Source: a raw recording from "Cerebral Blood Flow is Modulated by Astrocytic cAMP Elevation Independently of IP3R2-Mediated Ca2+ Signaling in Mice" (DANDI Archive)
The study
Astrocytes wrap the brain's blood vessels. The authors ask whether raising astrocyte cAMP affects vessel diameter, and whether calcium release through IP3R2 is needed. bPAC, a bacterial enzyme that makes cAMP under blue light, is expressed in mouse cortical astrocytes by AAV.

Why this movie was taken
It is one of many recordings of bPAC and control mice given a 1 s blue-light pulse; it was not chosen for what it shows. Male, 12 weeks, ketamine-xylazine anaesthesia; somatosensory cortex from above, one-photon macroscope. The file names the Itpr2 (IP3R2) mutant strain, but whether this animal is a knockout is not stated. Albumin-mScarlet labels plasma, so surface vessels are bright; cAMP and calcium are not shown. Left: fluorescence. Right: smoothed change from the first 18 s (grey none, white +5%, black -5%). Bright lines along both walls mean widening, dark lines narrowing, one of each movement. Blue light: 18.9-19.9 s; its leak can dim all vessels. Clip 0-119.2 s, 150 frames, four raw frames averaged each (0.8 s). Sideways shifts were corrected and broad brightness changes divided out; bleaching can still brighten vessels evenly. Scale unknown.

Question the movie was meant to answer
Does vessel diameter change after the light pulse and, if so, in which vessels, in which direction and when?

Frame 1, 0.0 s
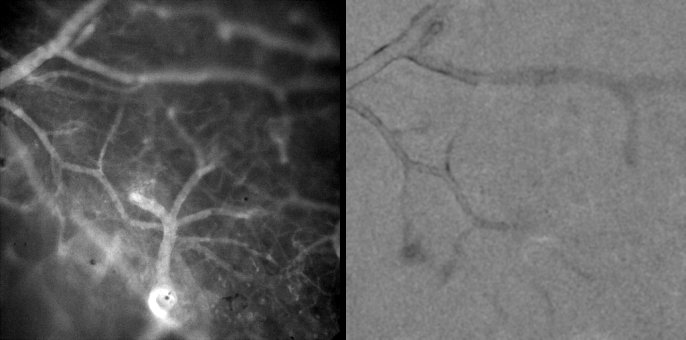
The filmed system is the surface circulation of the somatosensory cortex, with plasma albumin-mScarlet outlining the lumens. Pial arteries are wrapped in smooth muscle whose tone sets their diameter; they feed penetrating arterioles that dive into the cortex, while thin-walled veins collect the blood and change calibre mostly passively. Astrocyte endfeet ensheathe the vessels within the tissue. The blue pulse should make bPAC generate cAMP in those astrocytes, if this animal expresses it, testing whether they can alter vascular tone.

Before any light, one set of vessels is already narrower than its own 18 s average. Dark wall lines follow the large trunk and its long branch, and the thinner tree beside them, continuing into branches that end in diffuse dark patches, probably where arterioles dive. The broad tree converging on the intensely bright ring shows almost no matching wall signal. This contrast suggests that the first set is arterial, with active muscle, and the second venous, though neither is labelled by type.

Because the reference includes later moments, these arteries must be wider at some other time in the baseline. Spontaneous vasomotion or slow drift in tone under anaesthesia could explain this, so any response to light must exceed these resting swings.

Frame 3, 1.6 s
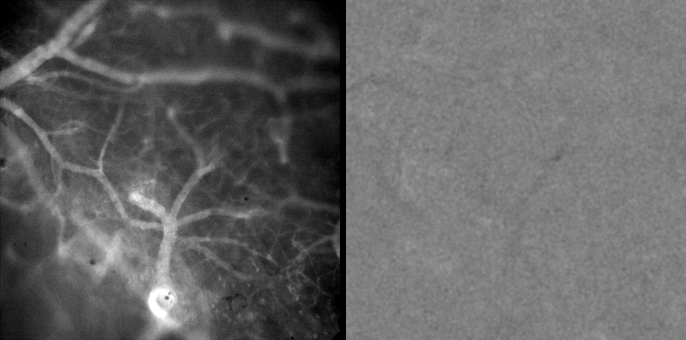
The arteries widen back to their resting average within about 1.6 s, well before the blue pulse, so light-driven astrocyte cAMP cannot be the cause. The thinner tree loses most of its dark wall lines by 0.8 s, except along its side branch and upstream stem, while the large trunk and its long branch still show theirs. By 1.6 s both systems are nearly featureless, and the diffuse patches at the presumed diving points have faded too.

Arterial smooth muscle is probably relaxing as its calcium falls, the widening phase of spontaneous vasomotion. Near-synchrony across separate branches suggests a shared drive, such as gap-junction coupling along the wall or a systemic pressure change, which would stretch the lumens passively. The speed argues against the slow drift in tone raised earlier. The presumed veins show only faint, one-sided traces near noise, which supports the arterial-venous assignment without proving it.

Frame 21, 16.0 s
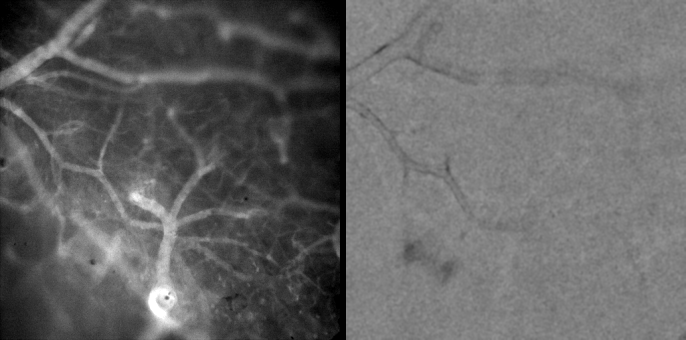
The arteries narrow again, still without blue light, so this is another spontaneous constriction. The first one ended in an overshoot: at 2.4 to 3.2 s the large trunk, its long branch and the thinner tree are about 2 to 4% wider than their average, and they stay slightly wide until about 8 s before settling. By 16.0 s, paired dark wall lines follow the trunk, the near part of its long branch and the thinner tree, which are about 3 to 8% narrower, and the diffuse patches at the presumed diving points return. Paired lines along the thinner tree mean narrowing, not sideways movement.

The same arteries took part at the start, which suggests a recurring event. Constriction followed by rebound widening and a slow return makes resting tone less steady than a fixed baseline, though too irregular here to call a regular rhythm. Smooth muscle calcium may rise together across the network, or a brief fall in arterial pressure may let the lumens recoil; the movie cannot separate them. The presumed veins remain nearly flat. The pulse will therefore probably arrive on unsettled arterial tone, making an early change hard to attribute to light.

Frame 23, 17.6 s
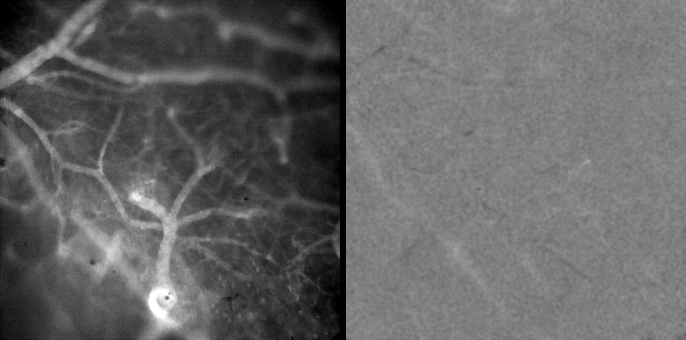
The arteries relax back to near their resting calibre before any blue light, so this constriction, like the first, reverses on its own within about 1.6 s. At 16.8 s the wall lines of the thinner tree are already faint and broken, and by 17.6 s they have almost gone; only weak traces, mostly of single walls, remain on the large trunk and its long branch. The diffuse patches have faded too. The repeated fast recovery fits a brief shared drive, such as a transient rise in smooth muscle calcium or a short pressure dip, perhaps linked to breathing.

A broad, blurred vessel running diagonally below the thinner tree now brightens faintly and evenly, without paired wall lines. It may hold slightly more plasma or sit at a different focus; widening is not shown.

I expected the pulse to meet unsettled tone, but the arteries now approach it near baseline. A brief narrowing alone would still not implicate light.

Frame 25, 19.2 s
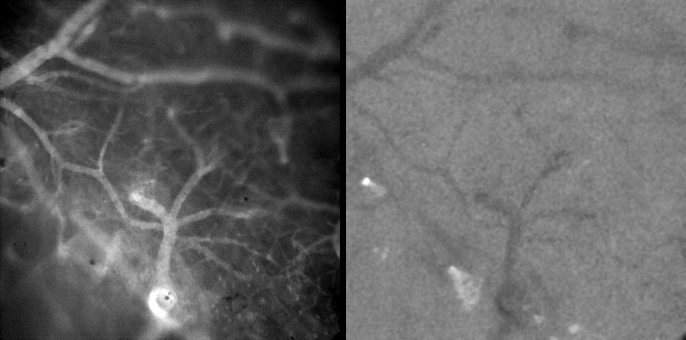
The blue light is now on, and astrocytes that carry bPAC should be starting to make cAMP, but no vessel yet shows a diameter change. The arteries entered the pulse near their resting calibre: at 18.4 s their walls are almost featureless, so the earlier constriction had ended. At 19.2 s the arterial trunk, its long branch and the thinner tree darken along with the presumed venous tree, which had stayed flat through both constrictions. The darkening fills the lumens rather than following paired walls, as expected if blue leak lowers vessel contrast. The sharp bright patches near the diagonal vessel are probably reflected or excited by the same light, not leaking plasma.

bPAC probably makes cAMP within this first second, but a signal must still pass from endfeet to smooth muscle. Calibre can be judged only once the leak clears. The diagonal vessel's faint, wall-less brightening persisted at 18.4 s, so it predates the light.

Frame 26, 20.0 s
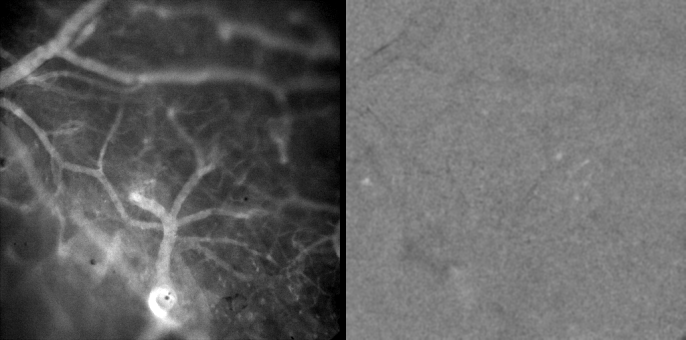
The arteries come out of the blue pulse very slightly narrowed, so no widening has developed about a second after light onset. The lumen-filling darkening that covered both arterial and presumed venous trees is gone within one 0.8 s step, far too abruptly and uniformly for muscle or blood volume, which confirms that it was leak. The sharp bright patches have nearly vanished too; leaked plasma albumin would have lingered.

Faint dark traces remain along both walls of the large trunk and along the thinner tree, while the presumed veins are back to baseline. The arteries are about 1 to 3% below their average calibre, less than in either spontaneous constriction. A small dip in resting tone explains this as well as any effect of light.

If bPAC is present, astrocyte cAMP is probably now elevated and will outlast the light until phosphodiesterases degrade it. Any vascular effect must therefore come later, through slower steps between endfoot and smooth muscle. The diagonal vessel's earlier brightening has given way to a slight dark patch, so it was not a steady trend.

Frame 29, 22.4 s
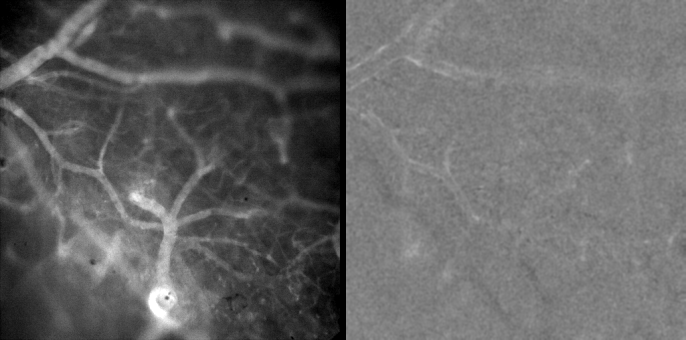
The arteries now begin to widen, about 2 to 3.5 s after the blue light came on. They are still flat at 20.8 s and show only a hint on the long branch at 21.6 s. By 22.4 s, faint paired bright wall lines mark the large trunk, the near part of its long branch and the thinner tree, so these lumens are expanding rather than shifting. The presumed venous tree shows no matching widening. The thinner tree's signal stops where it meets a venous tributary, which suggests that the arteriole dives or crosses there rather than draining into it.

Relaxing smooth muscle fits this pattern, and the delay leaves time for astrocyte cAMP to act through a signal from endfeet. However, the change is still small, spontaneous swings here were equally quick, and blue light alone can dilate cortical arterioles in other work. Only a larger or more sustained widening would stand out from the baseline.

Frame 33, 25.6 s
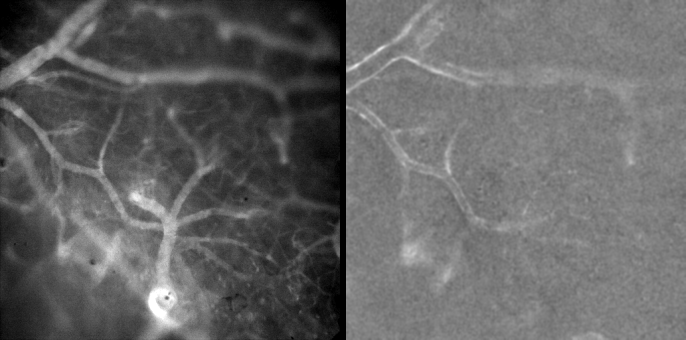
The arteries keep widening, and the response now exceeds every baseline swing, including the overshoot near 3 s. Paired bright wall lines strengthen progressively from 23.2 to 25.6 s on the large trunk, its long branch and the thinner tree, so both walls are moving outward; by 25.6 s these lumens are about 7 to 10% wider. The diffuse patches at the presumed diving points brighten too, as expected if penetrating arterioles hold more plasma. By 25.6 s the far end of the long branch has joined in.

The side branch beyond the venous junction also begins to widen faintly from about 24 s, as does one venous tributary. Neither took part in the constrictions before the light, so this branch probably belongs to the venous tree, and the arteriole more likely ends or dives near the junction than continues into it. The venous trunk leading to the ring still shows no paired lines.

A build-up over several seconds suits smooth muscle relaxing under a lasting signal, perhaps a dilator from endfeet with raised cAMP. A systemic pressure rise or blue light acting directly on muscle remains possible, and one trial cannot exclude either.

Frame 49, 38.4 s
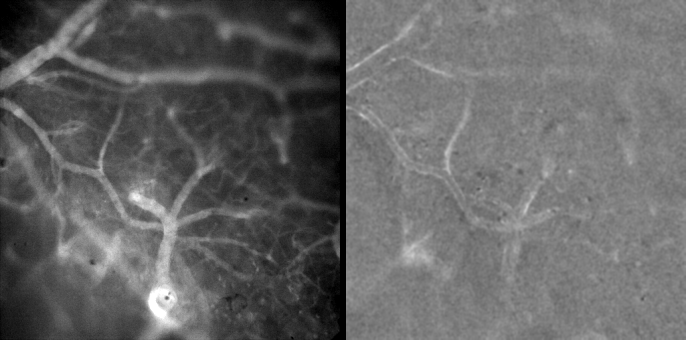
The arteries hold a sustained widening from 25.6 to 37.6 s, far longer than any baseline swing, so this is no ordinary brief fluctuation in tone. The trunk stays about 8 to 9% wide and its long branch about 10 to 12%. The thinner tree's ascending branch joins in stages: its lower end widened with the arteries, but its middle and upper parts follow only from about 26 to 28 s and are still growing at 36 s. This could be a slow spread of relaxation along the wall, or slow filling of a less contractile vessel. Smooth muscle is probably staying relaxed under a lasting signal, as persistent endfoot cAMP could provide.

Between 37.6 and 38.4 s the trunk and long branch lose about half or more of their widening in a single step, while the ascending branch keeps all of its own. This abrupt loss looks more like another short constriction than early recovery, though recovery remains possible.

The presumed veins join later and more slowly than the arteries: one tributary, faint from about 24 s, reaches about 8% with a mainly one-sided wall line, and the trunk toward the ring gains about 2% by 30 s and 3 to 5% by 38 s. Increased inflow probably distends them passively.

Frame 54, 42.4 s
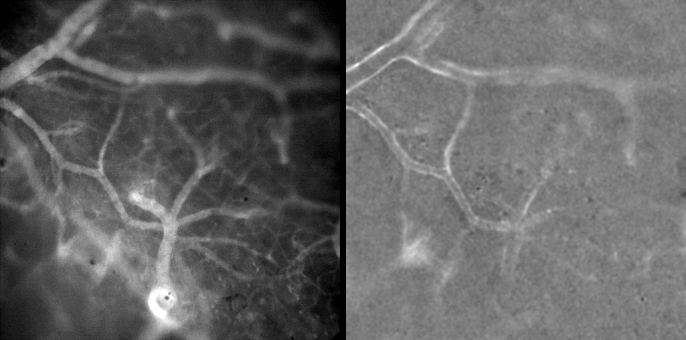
The arteries widen again, so the loss of calibre at 38.4 s was a brief interruption rather than the start of recovery. The large trunk and its long branch reach their least widened state at 39.2 s, about 3 to 4% above resting calibre, so between a quarter and two fifths of the dilation survives the dip. Paired bright wall lines then rebuild from 40.0 s and are strong on both by 42.4 s, at about 10 to 12%, with the thinner tree following a shallower version of the same course. The far, blurred part of the long branch and its descending end also fill with more plasma, as does a short side branch beside the trunk.

A brief constriction like those at 0 and 16 s, superimposed on a lasting dilation, explains this best. The ascending branch stays widened throughout, so the dip did not reach every vessel equally; a uniform pressure fall alone fits that poorly, although vessel stiffness could differ.

The presumed venous trunk keeps its faint paired lines through the dip, as slow, passive distension would. Dilation more than 20 s after the pulse fits persistent cAMP, but does not prove that astrocytes sustain it.

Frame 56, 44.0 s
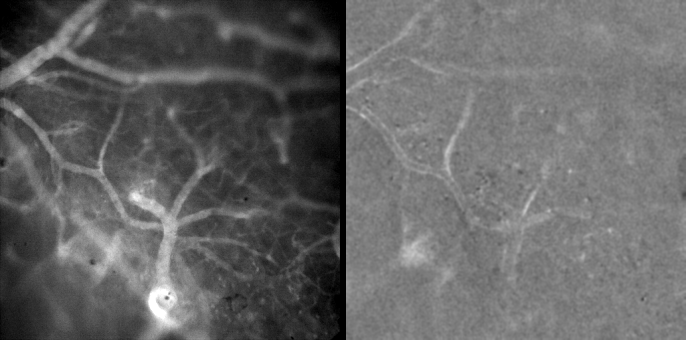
The arteries narrow again within 1.6 s, repeating the dip at about 39 s, so brief constrictions keep interrupting the dilation. The large trunk and long branch weaken slightly by 43.2 s, and by 44.0 s only faint bright wall lines remain; the branch's far, descending end has nearly returned to its resting signal. The thinner tree loses part of its widening too. These walls stay faintly bright rather than turning dark, so the arteries approach resting calibre without clearly falling below it, as expected if brief contractions ride on more relaxed muscle.

The ascending branch again keeps most of its widening, strengthening the case against a uniform pressure fall alone. It may have stiffer walls or less contractile muscle, or a local dilator may hold it open.

The presumed venous tributary and trunk also keep their wall lines, consistent with slow passive emptying, although the tributary's remains mainly one-sided. Whether the arteries rebound will show if this is another dip or the start of recovery.

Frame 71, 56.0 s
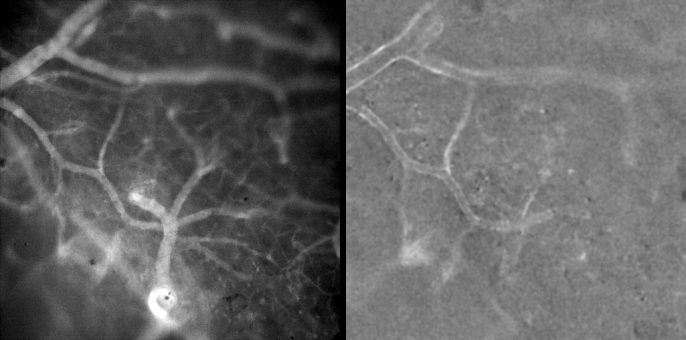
The arteries rebound, so the narrowing at 44 s was another dip rather than the start of recovery. It came in two steps: after a partial recovery at 44.8 s, the large trunk and long branch fall to resting calibre or just below at 45.6 s, while the thinner tree keeps about 3 to 6% of widening and the ascending branch is barely affected. Paired bright wall lines return on the trunk and long branch from 47.2 s, and from 48.0 to 56.0 s both hold a fairly steady second plateau, about 6 to 7% and 8 to 10% wide, slightly below the first. The long branch's descending end refills too.

Smooth muscle therefore probably still receives a relaxing drive about 37 s after the pulse, with brief contractions able to override it mainly in the large artery. Such persistence fits slowly cleared astrocyte cAMP, but a lasting systemic shift could do the same.

The presumed venous trunk stays about 4% wide through both dips, while the tributary slowly gives back part of its widening, from about 8% to 5%. The veins therefore smooth out the fast arterial changes, as slow passive filling would.

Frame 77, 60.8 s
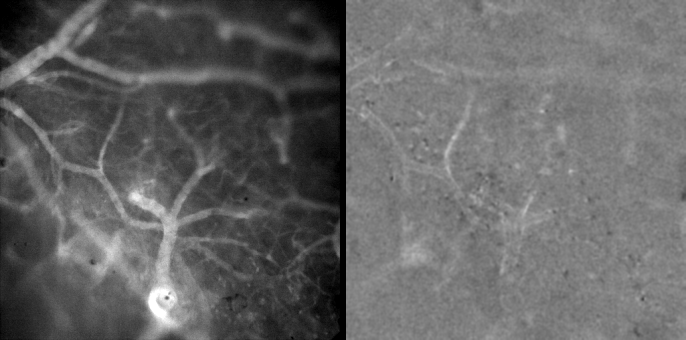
The large artery loses its widening again, and this time more of the thinner tree follows. Its trunk and long branch stay clearly dilated through 57.6 s, with paired bright wall lines and a refilled descending end, then lose nearly half of it in one step by 58.4 s and remain only about 3% above resting calibre from 59.2 to 60.8 s. The thinner tree declines more gradually, keeping only faint walls, and the diffuse patch at its presumed diving point dims. No dark pairs appear, so the arteries are not clearly constricted below baseline.

Smooth muscle is probably regaining tone, either in another brief contraction or because the relaxing drive is waning as astrocyte cAMP is broken down. The loss lasts longer than the dips at 39 and 44 to 46 s and the thinner tree shares more of it, which favours recovery slightly, but earlier rebounds make that unsafe to conclude.

The ascending branch is now at its widest and the presumed venous trunk holds steady, so both follow a much slower course than the large artery; the venous tributary keeps narrowing slowly.

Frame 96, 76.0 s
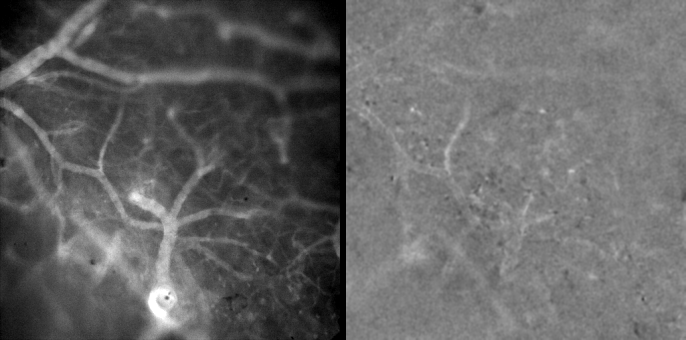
The large artery rebounds several times in quick succession, so the decline at 60.8 s was not a smooth recovery, and my slight lean toward recovery came too early. Paired bright wall lines return on its trunk and long branch, and on the thinner tree, at 63.2 s, again at about 67 s and again at about 70 s. Between these peaks calibre falls sharply, reaching rest at 64.8 s and falling to about half its peak widening at 68.0 s. The peaks shrink from about 6 to 8% near 67 s to only about 2 to 3% by 76.0 s, so the average calibre drifts down.

Arterial muscle is probably regaining tone as the relaxing drive wanes, perhaps through cAMP breakdown, about 55 s after the pulse. The interplay of waning drive and repeated contractions every 3 to 4 s resembles vasomotion; in ear arterioles of conscious mice, calcium-driven oscillations reach about 0.25 per second (PMC4188025). Calcium is not shown here, and arterial pressure swings could produce the same beat.

The presumed venous trunk does not follow these swings, nor does most of the ascending branch, which makes whole-field movement or focus a poor explanation for them.

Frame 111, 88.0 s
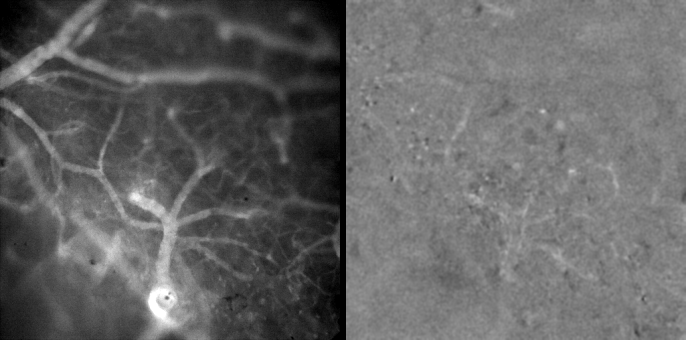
The arteries widen twice more, weakly and briefly, and by 88.0 s the large artery is back at resting calibre. The trunk and long branch regain about 3 to 6% at 77.6 s, drop to rest at 79.2 s, then hold about 4 to 5% from 80.8 to 83.2 s, with the thinner tree sharing both rises. This fades by 85.6 s, and the patches at the presumed diving points are gone by 88.0 s. Smooth muscle is probably back near resting tone about 69 s after the pulse, as a waning drive such as falling astrocyte cAMP would allow, though another rebound remains possible.

The ascending branch loses signal at its lower end by 88.0 s, together with the arteries, but its middle and upper parts remain clearly widened. Its recovery is therefore only partial and much slower than that of the large artery.

A fine curved vessel beyond the presumed veins turns bright within about 1.6 s, between 75.2 and 76.8 s, and stays bright. Its neighbours do not change with it, so a local shift in red cell content, leaving more labelled plasma in the lumen, is a better guess than focus. Another small vessel beside the venous trunk brightens on and off, perhaps for the same reason.

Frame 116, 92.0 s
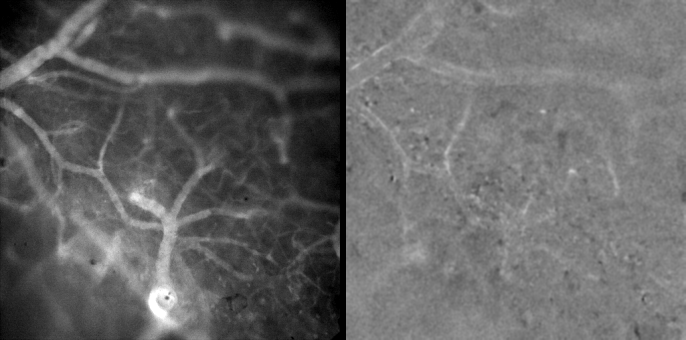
The arteries dilate again, about 73 s after the pulse, so near-resting calibre at 88.0 s was another dip and not settled recovery. The patch at the presumed diving point, the upper thinner tree and the lower end of the ascending branch brighten first, by 89.6 s. By 92.0 s paired bright wall lines mark the large trunk and near part of its long branch, about 4 to 6% wide, while the branch's far, descending end gains little. The rest of the ascending branch hardly changes, because it had kept its widening.

Smooth muscle probably still has some relaxing drive, or the arteries have entered slow oscillations in tone that the light may have amplified. Lingering astrocyte cAMP fits the first, but repeated returns this late make spontaneous vasomotion or systemic pressure swings harder to dismiss. The presumed venous trunk shows only faint, fluctuating lines that do not strengthen with the arteries, so this widening remains mainly arterial.

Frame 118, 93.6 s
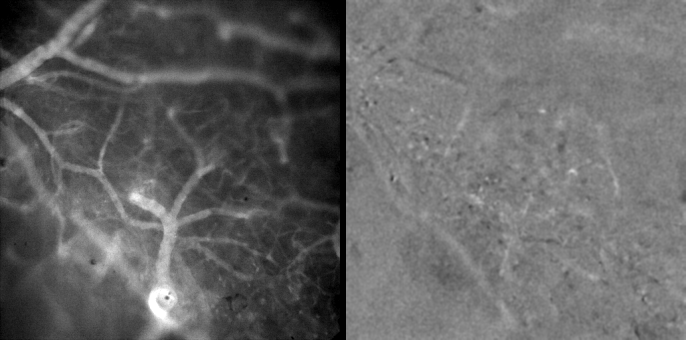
The arteries abruptly lose their latest widening and briefly constrict below resting calibre, about 74 s after the pulse. The trunk and long branch have lost much of it by 92.8 s. By 93.6 s dark lines follow the near part of the long branch and the thinner tree. Both walls of the long branch move inward, by about 4% of its width, and the thinner tree is about 2 to 3% narrower, while the large trunk only returns to rest. The patches at the presumed diving points darken too. The ascending branch fades at its lower end but keeps its widening farther up.

Smooth muscle is probably contracting again across the arterial network, as in the constrictions before the pulse, but less strongly, with little relaxing drive left to hold the lumens open. The blurred diagonal vessel brightens over the same interval. It did not do so in the dips near 38, 45 or 58 s, so it is not a regular partner of the constrictions, and the weak wall lines beside the presumed venous trunk barely change. A focus shift is therefore a poor explanation for the narrowing; a fall in arterial pressure is not excluded.

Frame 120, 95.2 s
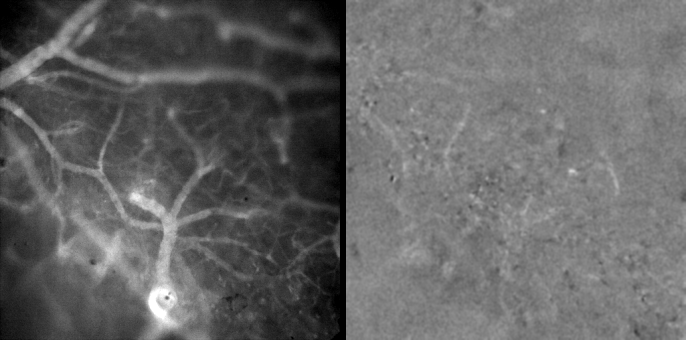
The arteries reopen from their narrowing within 1.6 s and settle near resting calibre, so the constriction at 93.6 s was as brief as those before the pulse. The dark line on the near part of the long branch is fainter by 94.4 s and gone by 95.2 s, leaving weak bright traces there and along the upstream thinner tree, where about 3 to 5% of widening returns. These are too small to count as a new dilation. The lower end of the ascending branch regains some signal, while its upper part, still wider than at rest, has hardly changed throughout.

Smooth muscle is probably relaxing after a short contraction that swept the trunk, long branch and thinner tree together. The presumed veins show no matching narrowing or recovery, as expected if the event was arterial rather than a movement of the whole field. The blurred diagonal vessel fades over the same interval, which may be a coincidence. About 76 s after the pulse, little of the earlier dilation persists in the large artery, although another rebound is possible.

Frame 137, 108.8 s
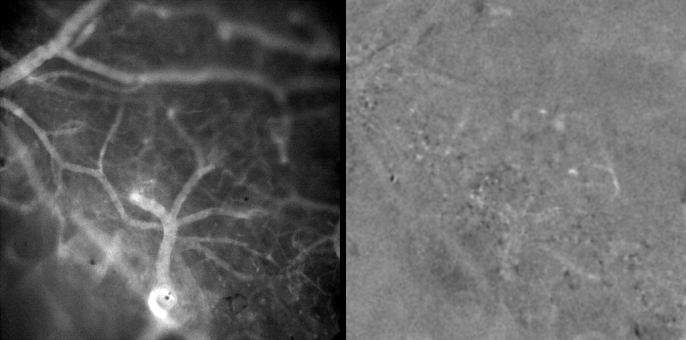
The arteries now stay close to resting calibre for most of 14 s, without the strong rebounds that followed earlier dips, so the post-light dilation of the large artery has largely ended. The large trunk and long branch remain within about 3% of rest, and the upstream thinner tree brightens weakly at 106.4 s; none builds into sustained widening. Smooth muscle has probably regained its tone about 80 to 90 s after the pulse, as falling astrocyte cAMP would allow, though this cannot show that cAMP caused the dilation.

At 108.8 s thin dark lines appear. On the long branch both walls move slightly inward and the patches at the presumed diving points darken, which suggests another brief, weak constriction; on the trunk one wall darkens as the other brightens, so there it is mostly a small movement. The ascending branch still keeps about half of its peak signal.

The presumed venous trunk now has a line mainly along one wall, so part of its late signal is sideways movement, while the side branch beyond the arterial junction stays slightly widened along both. The fine curved vessel stays bright throughout this interval. Its steadiness while arterial calibre fluctuates argues against control by arterial inflow alone.

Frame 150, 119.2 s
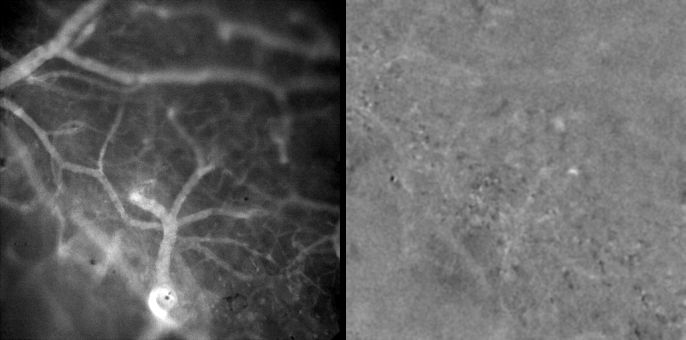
The arteries end the recording at or slightly above resting calibre, 100 s after the pulse, with no further strong rebound. The dark traces at 108.8 s fade, return weakly near 115.2 s and are gone by 119.2 s, so they stay within baseline variation. The ascending branch has lost most of its signal but keeps roughly a quarter to a third of its peak, so the slowest arterial segment has not fully recovered.

The fine curved vessel loses its brightness between 112.8 and 116.0 s while the arteries hardly change. Local flow is the best guess, since returning red cells would displace labelled plasma; a focus change limited to one vessel is less likely. The presumed venous trunk keeps a faint line, mainly along one wall.

Overall, the mainly arterial widening began 2 to 3.5 s after light onset, was repeatedly interrupted, and largely ended by 80 to 90 s. Astrocyte cAMP relaxing smooth muscle could explain this, but one trial cannot exclude direct light effects or systemic changes, and the unstated genotype leaves IP3R2's role untested.

